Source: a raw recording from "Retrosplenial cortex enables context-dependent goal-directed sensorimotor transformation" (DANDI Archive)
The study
Thirsty head-fixed mice learn to lick for water within 1 s of a brief single-whisker deflection, but only while one of two alternating background noises plays; licking after a tone is always rewarded. The study asks how context changes the flow of cortical activity from sensation to movement.

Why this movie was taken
It is one of many sessions, here a calcium-insensitive control. Awake female mouse PB194 (P85) carries GFP (line inferred), so brightness reflects blood, movement or stray light, not calcium. One panel shows left dorsal cortex through the skull; no single cells. Anterior right, lateral up, midline at bottom; the top right corner is outside the brain and can flicker. Approximate atlas positions (% from left, top): whisker S1 (36,42), tongue/jaw S1 (61,41), tongue/jaw M1 (74,52), whisker M1/M2 (70,81), retrosplenial (43,90). Whisker-unrewarded pink noise. Events: 2.9 and 20.0 s whisker, 11.2 s no-stimulus trial, all without lick response; 28.1 s tone, first lick ~28.7 s, water. Other movements are unlisted. Grey is dF/F minus each pixel's 25th percentile, -2.7% black to +3.3% white; 15 raw frames averaged (0.15 s per frame), smoothed, no haemodynamic, motion or bleaching correction. Pixels 27.8 µm.

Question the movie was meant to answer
Without a calcium signal, does brightness change around stimuli, licking or at other times, and where?

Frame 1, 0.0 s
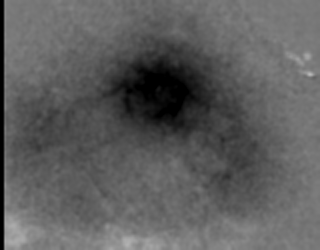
Seen through the skull, the left dorsal cortex of this awake mouse carries signals from whisker and mouth sensory areas to the motor areas that drive whisking and licking. In the main experiment, a calcium indicator would report how context changes that flow. Here the cells carry GFP, which does not respond to calcium, so the tissue mainly reveals its blood supply. Active neurons and astrocytes make arterioles dilate, and over about a second or more the added haemoglobin absorbs both excitation and emitted light, dimming the cortex. The coming whisker, no-stimulus and tone-lick trials test whether such changes could pass for neural activity.

The cortex is already far from uniform, 2.9 s before the first whisker deflection. Lateral somatosensory cortex between the whisker and tongue/jaw areas is very dark, at or near the display floor and below its own 25th percentile. Weaker darkening reaches frontal motor cortex and posterior lateral cortex, while tissue along the midline is brighter. This pattern probably reflects raised blood volume, perhaps following orofacial movement before the recording, and a thin dark line at the patch's posterior edge could be a vessel. One frame cannot exclude tissue displacement, but this stimulus cannot be the cause.

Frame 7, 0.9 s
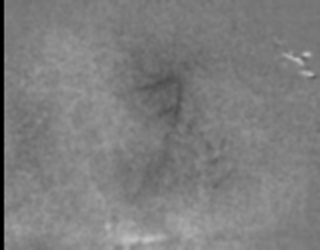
Blood volume in the lateral somatosensory cortex is probably falling back, so less haemoglobin absorbs the GFP light. The dark patch holds for the first 0.3 s, then fades mostly between 0.5 and 0.9 s, recovering from at or near the display floor to slightly below mid-grey. Frontal motor and posterior lateral cortex recover too. The medial cortex instead dims a little until about 0.5-0.6 s before clearing, so the regions do not change in step.

As the diffuse shadow lifts, branching dark lines emerge within the patch and are the last part to remain. This supports a vascular origin: capillary-rich tissue seems to clear first, while surface vessels, arterial or venous, still hold extra blood. Slight displacement could also sharpen these lines, and the recovery is brisk for blood flow, so movement may contribute. Since GFP does not sense calcium and no listed stimulus has occurred, this several-percent swing shows how large a non-calcium signal can be.

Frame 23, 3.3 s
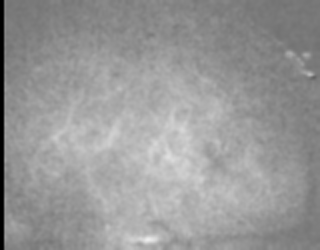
Blood volume probably keeps shifting between cortical territories rather than simply settling. By 1.4 s, the lateral somatosensory patch has largely cleared, but a darker area stands out medially, between whisker S1 and the midline, probably in limb or trunk somatosensory cortex. It weakens, remains visible through a broader dimming at 2.1-2.5 s, then is largely lost as most of the cortex brightens by 2.9 s. Local vascular changes thus seem to ride on a slower, shared fluctuation, perhaps from arousal, vessel tone or unlisted body movement.

The rise is already present around whisker deflection, too early for stimulus-evoked blood flow. By 3.3 s, the brightest tissue lies anteromedial to whisker S1 and contains branching bright lines. These probably mark vessels holding less blood, although slight displacement could also produce them. Whisker S1 shows no distinct focal peak, so this post-stimulus brightness could be mistaken for a calcium response if its earlier onset were ignored.

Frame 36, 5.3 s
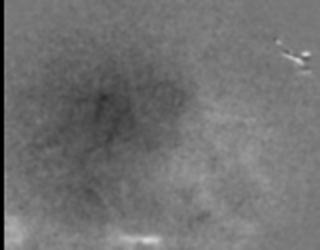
Blood volume probably rises in posterior cortex first, while anterior lateral cortex keeps less blood for over a second longer. From 3.9 s posterior cortex dims, and an oblique dark line, probably a filled surface vessel, appears along the lateral side of whisker S1, then fades. Tissue around tongue/jaw S1 instead brightens again, most strongly at about 4.7 s.

Between 5.0 and 5.3 s this bright zone fades and a broad shadow falls over whisker S1, spreading posteriorly and toward tongue/jaw S1. Branching dark lines at its core suggest engorged vessels. In other work, sensory-evoked hyperaemia begins within about a second and peaks a second or two later, so a whisker contribution at 2.4 s cannot be excluded. However, the drop is abrupt and broad, and a comparable lateral shadow was present before any listed stimulus. Unlisted movement, shifting tissue or blood, is at least as likely; bright features beyond the brain edge change from 5.0 s.

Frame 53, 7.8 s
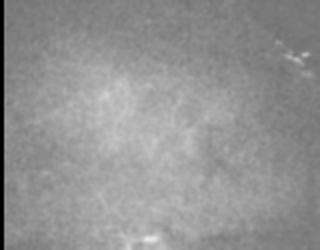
Blood volume probably peaks in the surface vessels over somatosensory cortex, then drops quickly. The shadow is deepest over whisker S1 at 5.4 s, about 1.8% below that tissue's 25th percentile. It then eases slightly, and by 5.7-5.9 s extends medially while its core resolves into a branching network of dark lines in and anteromedial to whisker S1. These lack obvious bright flanks, which favours added haemoglobin over a simple tissue shift. Yet most of the shadow is gone by 6.2 s, whereas in other work evoked hyperaemia usually takes seconds to subside, so movement may still contribute.

After near-uniformity at 6.6 s, a weaker dimming develops over tongue/jaw S1 and M1 by 6.9-7.4 s, and also posteriorly, sparing whisker S1. Unlisted orofacial movement could drive it, but that is a guess. By 7.8 s most of the cortex brightens abruptly, especially whisker S1, where a bright spot sits where a vessel was dark at 5.3 s. That vessel probably now holds less blood. With no listed stimulus nearby, this calcium-free rise could pass for sensory activation.

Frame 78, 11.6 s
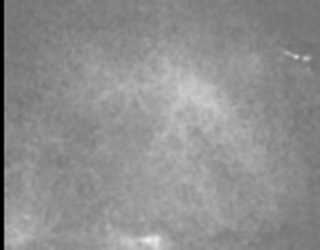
Blood volume probably swings again, with posterior cortex refilling most. By 8.4 s the overall brightening has eased and posterior cortex drifts darker, while a thin bright line runs from tongue/jaw S1 toward medial frontal cortex, with a fainter one posteromedially. Both head toward the midline, so they are probably draining veins holding less blood, though slight displacement could also expose vessel edges. Diffuse tissue between whisker and tongue/jaw S1 then brightens to a peak near 9.4 s. Branching lines within it are brightest at the same moment, so vessels and tissue seem to empty together.

Between 9.6 and 10.2 s all regions dim in step, but posterior and posteromedial cortex, behind and medial to whisker S1, darkens furthest, probably refilling with blood, while a band through tongue/jaw S1 toward motor cortex stays bright. The shadow lightens from 10.4 s. At 11.1-11.3 s the whole cortex brightens again, by nearly 1%, to above 2% in tongue/jaw S1, together with a patch of anterolateral frontal cortex. This rise spans the no-stimulus trial at 11.2 s and begins just before it, so trial-aligned change here need not reflect any stimulus. Spontaneous vasomotion, arousal or unlisted movement could all drive it.

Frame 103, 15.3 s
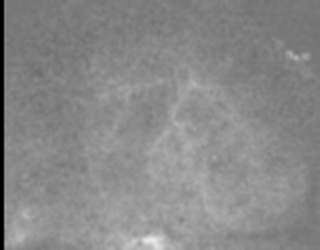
Blood volume probably surges briefly around tongue/jaw S1, and the surface vessels there then hold less blood than usual. The bright zone left from the last cycle fades by 12.2 s as a thin bright vessel shows on its posterior side. After a weak rebrightening and near-uniformity at 13.5 s, a compact shadow appears by 14.1 s between whisker and tongue/jaw S1, sparing medial cortex. It has mostly lifted by 14.7 s. By 15.3 s branching bright lines cross the same territory, including the vessel seen at 12.2 s, as if arteries had constricted after dilating.

This shadow arrives about 2.9 s after a no-stimulus trial, so a similar one after the whisker deflection need not have been sensory-evoked, which weakens that possibility. Unlisted orofacial movement or arousal could drive both. The shadow comes and goes quickly for blood flow, and its core pairs dark streaks with bright edges, so slight tissue displacement probably contributes.

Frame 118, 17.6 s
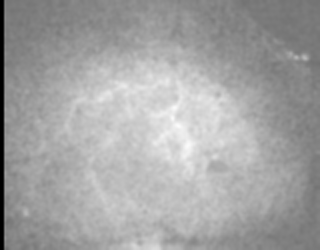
Cortical blood volume probably rises broadly, then falls to the lowest level yet, as surface arteries constrict. The branching vessels around tongue/jaw S1 are brightest at 15.6 s while posterior cortex darkens. The shadow then spreads forward, reaching anterior lateral cortex about 0.6 s later, until by 16.5 s most of the cortex is dim and the vessel tree nearly lost. As after 3.9 s, posterior cortex refills first.

By 16.8 s the tissue clears. By 17.6 s diffuse cortex has risen by roughly 2%, and by about 2.7% around tongue/jaw S1, and the same tree stands out brighter still, including its branch curving around the lateral side of whisker S1. These vessels lack obvious dark flanks, which favours lost haemoglobin over displacement, and the corner outside the brain stays steady, which argues against lamp flicker. Arousal or unlisted movement could drive this.

A sharp-edged dark spot between the motor areas follows its surroundings at about three-quarters of their amplitude, in dim and bright moments alike. A steady extra light there probably dilutes the signal, so it is neither a filled vessel nor camera saturation. No listed event falls in this interval, so the rise is not stimulus-evoked.

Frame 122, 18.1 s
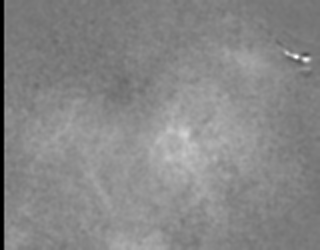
Blood volume probably rebounds across the cortex as the constricted arteries relax and refill. Diffuse tissue loses most of its roughly 2% gain within about 0.6 s, and the bright vessel tree fades with it. The lateral trunk is nearly lost by 18.0 s, whereas the medial branches beside tongue/jaw S1 persist as a small cluster. In mice the middle cerebral artery feeds this region from the lateral side, so the order could mean that upstream segments refill first. Unlike the earlier posterior-first refills, the deepest new shadow lies at the lateral edge of whisker S1.

Bright features beyond the brain edge sharpen and gain dark flanks from 18.0 s, and a patch of anterolateral frontal cortex brightens by 18.1 s. Both suggest movement, as around the 5.0-5.3 s shadow. Dimming was already under way, so movement may add to it rather than start it. All this precedes the 20.0 s whisker deflection.

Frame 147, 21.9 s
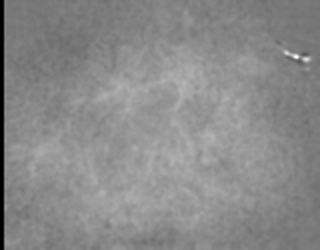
Cortical blood volume probably surges once more, then falls sharply as surface arteries constrict. The shadow at the lateral edge of whisker S1 deepens at 18.8 s and spreads to motor cortex, which is darkest at 19.4 s, while posterior lateral cortex already brightens. Most tissue starts to brighten by 19.8 s, and at 20.1 s a branching vessel tree from whisker to tongue/jaw S1 shines above it. The rise was under way before the 20.0 s whisker deflection, which therefore did not start it.

The tree stays bright at 20.7 s, weakens near 21.0 s, and stands out again at 21.6 s as diffuse brightness reaches a second peak. Vessels and tissue brighten together, so this does not show arteries constricting before capillary-rich tissue empties. By 21.9 s most tissue dims. A sensory-evoked contribution is possible, but the dimming is not focused on whisker S1 and resembles earlier spontaneous rebounds.

From 20.4 s the features beyond the brain edge regain their dark flanks and the anterolateral frontal patch brightens. A small facial movement after the deflection could do this, but the same pair of changes came at 18.1 s with no listed event.

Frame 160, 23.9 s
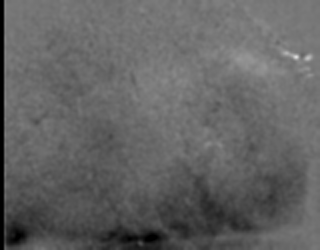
Blood volume probably rises in lateral somatosensory cortex, falls over most of the cortex, then rises abruptly near the midline. At 22.2 s a shadow forms between whisker and tongue/jaw S1, with a thin bright vessel at its anterior edge. It fades by 22.8 s while cortex medial to it brightens. By 23.3 s brightness extends into motor cortex, and that vessel, probably constricted, stays bright to 23.6 s.

A lateral shadow also came about 2.1-2.4 s after the first whisker deflection, so an evoked contribution cannot be excluded. The no-stimulus trial had one too, however, about 2.9 s after it, and two whisker trials cannot settle this.

Within 0.3 s the brightness then collapses, by nearly 2% in limb somatosensory and medial motor cortex, and by 23.9 s medial motor cortex and the midline are darkest, near the floor in places. Retrosplenial darkening began earlier. Filling of the sagittal sinus and medial vessels is possible, but such speed suggests that body movement, shifting tissue or raising venous pressure, contributes. No listed event falls here.

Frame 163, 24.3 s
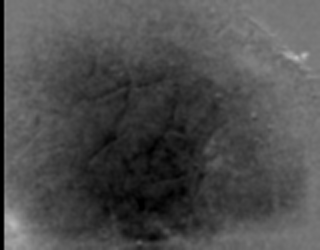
The mouse probably makes an abrupt body movement that shifts the brain and skull in the image, while blood volume also appears to rise across somatosensory cortex. Dimming spreads from the midline by 24.0 s. At 24.1 s surface vessels suddenly stand out across the cortex, many dark on their lateral side and bright on the medial side. Small dark-bright spots near the motor areas, probably on the skull, suggest the whole preparation moved, which supports the movement proposed at 23.9 s.

Displacement alone does not readily explain the next 0.15 s, when the vessel edges soften yet diffuse tissue darkens further. The core, near the floor, now lies in probable limb and trunk somatosensory cortex, medial to whisker S1. Straining could raise venous pressure and engorge tissue faster than neurovascular coupling, though a focus or illumination change could contribute. The posterior midline flips from dark to bright, which argues against sustained sinus filling there. No listed event falls here.

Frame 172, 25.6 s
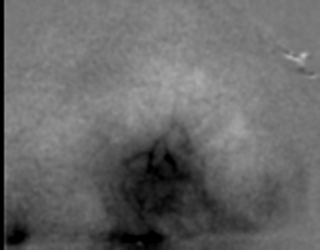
Blood volume probably surges in limb and trunk somatosensory cortex, medial to whisker S1, as the arteries supplying it dilate. The core reaches the display floor by 24.6 s and is largest at 24.8-24.9 s, so the loss there exceeds 2.7%. Dark branches converge on it from the lateral side, probably middle cerebral artery branches, and now lack the bright flanks seen at 24.1 s, favouring added haemoglobin over displacement. The location suits neurovascular coupling to body movement and makes the general venous engorgement I proposed at 24.3 s less likely as the main cause.

Between 24.9 and 25.2 s the shadow shrinks abruptly while some flanked vessel edges briefly return, so movement probably contributes to that step. By 25.6 s a lateral and anterior arc of cortex has brightened above baseline, probably losing blood, while a forked dark vessel network persists in the core. The posterior midline flips to dark by 25.5 s. No listed event falls here, and the tone is still 2.5 s away.

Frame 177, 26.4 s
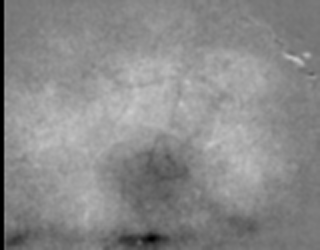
Blood volume in limb and trunk somatosensory cortex probably drains back as the dilated arteries recover their tone. The core rises steadily from near the floor to modestly below mid-grey over 0.8 s, while its forked vessel network thins and fades in place, leaving a faint loop. No flanked vessel edges return, so this phase looks more haemodynamic than the abrupt step before 25.2 s, although motion cannot be excluded.

The surround meanwhile loses blood. Brightness peaks lateral to the core near 25.9-26.1 s, then broadens across whisker and tongue/jaw S1 into motor cortex. Thin dark vessels, probably middle cerebral artery branches, stand out there against the brightened tissue. In other work, activated cortex can be ringed by constriction; a shared fall in blood volume would also fit.

The dark band toward medial frontal cortex breaks up last, and a near-floor spot persists beside retrosplenial cortex, possibly a draining vein or the sinus. The tone's baseline is therefore already drifting, 1.7 s beforehand.

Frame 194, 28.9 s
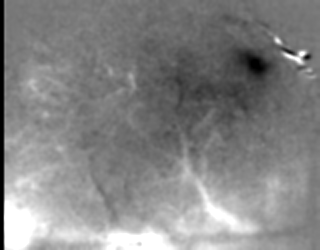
The mouse probably moves in response to the tone, shifting brain and venous blood near the midline within a few tenths of a second. Beforehand, the broad brightening collapses between 26.9 and 27.3 s. A dark vessel toward medial frontal cortex stands out at 27.6 s, probably engorged, and medial cortex and the posterior midline are already brightening by 28.1 s.

Abruptly, at 28.35 s and about 0.35 s before the first recorded lick, far anterolateral frontal cortex flips from a bright patch to a dark spot, the posterior midline jumps toward the display ceiling, and a vessel along the lateral side of whisker S1 appears bright on one side and dark on the other. These fit displacement; in other work chewing and licking are among the strongest drivers of brain movement (PMC12119086). By 28.9 s the former near-floor midline spot is also at the ceiling, and a bright branching vessel, close to the earlier dark one, joins the midline. It is probably a draining vein losing blood, as such veins do at locomotion onset (PMC11931294), but displacement or stray light could contribute.

Cortex around tongue/jaw S1 dims from about 28.7 s, 0.6 s after the tone and no later than the first lick, so the tone or lick preparation is a likelier trigger than licking. Without calcium sensing, these changes could pass for neural activity.

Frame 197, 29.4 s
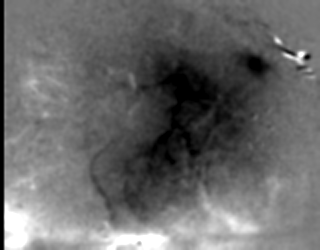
Blood probably floods tongue/jaw and then limb somatosensory cortex as the arteries supplying them dilate. At 28.9 s only a faint dark branch crosses tongue/jaw S1. By 29.1 s it sharpens and extends posteromedially, by 29.3 s it thickens, and by 29.4 s diffuse shadow reaches the floor around it and spreads medial to whisker S1, which has lost about 1.4%, less than half the loss at tongue/jaw S1. The branch darkens roughly 0.2 s ahead of the tissue beside it, and this order, with the lack of bright flanks, favours arterial dilation over displacement. The bright vessel toward medial frontal cortex meanwhile fades from its lateral end first, as a vein refilling from upstream would, though the spreading shadow could also hide it.

This comes about 0.4-0.7 s after the first lick, within the range of early hyperaemia in other work. Dimming had begun by the time of that lick, so the tone or lick preparation perhaps started it. The forked pattern medially resembles the earlier surge without a listed event, so it is not specific to licking.

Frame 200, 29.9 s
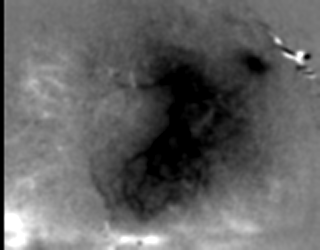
Arterial dilation probably now fills the capillary-rich tissue of tongue/jaw and limb somatosensory cortex, 0.7-1.2 s after the first lick. The core expands fastest by 29.6 s, when shadow swallows the tissue between the forked branches. Growth then slows while fine dark branches sharpen along its posteromedial margin, apparently more distal vessels filling. With the core at the display floor, its true peak is hidden. The edges stay unflanked and features beyond the brain edge barely change, so blood explains this phase better than movement.

Whisker S1, only moderately dimmed, regains about 0.4% beside the core, even as a dark branch along its lateral side lengthens posteriorly. Mouth and body movement fits this territory, but tone and reward arousal overlap in time.

The bright vessel toward medial frontal cortex is mostly gone by 29.6 s, although the dense shadow stops short of its medial part, which favours venous refilling over masking. A curved posterior vessel loses its dark lateral arc, perhaps a vein clearing.

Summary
In this mouse GFP ignores calcium, so cortical brightness mainly tracks how much haemoglobin absorbs light, mixed with movement. Blood volume never settles. At 0.0 s lateral somatosensory cortex is near the display floor, and it clears by about 1.4 s. Most of the cortex then brightens and dims largely in step, roughly every 1.5 s until about 15 s, with local shadows on top; two refills start posteriorly (3.9 and 15.6 s). A surface vessel tree brightens strongly at 17.6, 20.1 and 21.6 s, probably as arteries constrict.

From 23.6 s brightness collapses, and a probable body movement shifts the image (clearest at 24.1 s). Limb and trunk cortex, already dimming at 23.7 s, darkens below the floor by 24.6-24.9 s, with a forked vessel network still dark at 25.6 s. After the 28.1 s tone, tongue/jaw S1 dims from about the time of the first lick (28.7 s) and a dark branch crosses it. Shadow then fills mouth and limb cortex by 29.9 s, while whisker S1 loses less than half as much. Arterial dilation serving active cortex is the likeliest cause, though neural activity was not measured.

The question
Yes: brightness changes by several percent without calcium sensing, often with no listed event (0.0, 5.4, 17.6 and 24.6-25.6 s). Around the tone and lick, anterolateral frontal cortex and the posterior midline jump at 28.35 s, before the lick. In another session of this mouse similar jumps come just before recorded first licks, and at unlisted times too, so they probably mark movement. Tongue/jaw and limb cortex then dim strongly from 28.7 to 29.9 s. At both whisker deflections and the no-stimulus trial (2.9, 20.0 and 11.2 s), brightness was already rising beforehand, and lateral shadows followed 2-3 s later, so none can be called evoked.

The movie therefore shows clearly that non-calcium signals occur and where. It answers stimulus or lick locking only partly: there is one lick trial, and movement and blood are not separated. After the first tone lick in the other session, the main shadow came about 2.5 s later, so its delay is not fixed.

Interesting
1. Surface vessels and diffuse tissue mostly brighten and dim together, with no lead at 0.15 s resolution. Only at the tone and lick does a dark branch run about 0.2 s ahead of adjacent tissue. In other work dilation onsets overlap along the cortical vascular tree (PMC8270975). Moderately sure. Test: image vessel diameter with two-photon microscopy, and haemoglobin with fast green reflectance.

2. Refilling started posteriorly at 3.9 and 15.6 s but laterally at 18.1 s, and at 9.6-10.2 s all regions fell in step. It could be local vasomotion, arousal or fidgeting, which drives much spontaneous blood signal in awake mice (PMC8802326). Low confidence in any travelling order. Test: measure phase over long rest recordings with pupil and face video, then block noradrenergic signalling.

3. The midline is not tied to somatosensory blood volume: the core is dark in both surges, yet the posterior midline is dark at 25.6 s and near the ceiling at 28.9 s, when a vessel joining the midline also brightens. Large draining veins lose haemoglobin early in locomotion (PMC11931294), so veins may empty before arteries fill the cortex, or the brain may shift beneath bright edges. The difference is clear, its cause uncertain. Test: register images to skull landmarks, add isosbestic illumination, and record body movement and breathing.

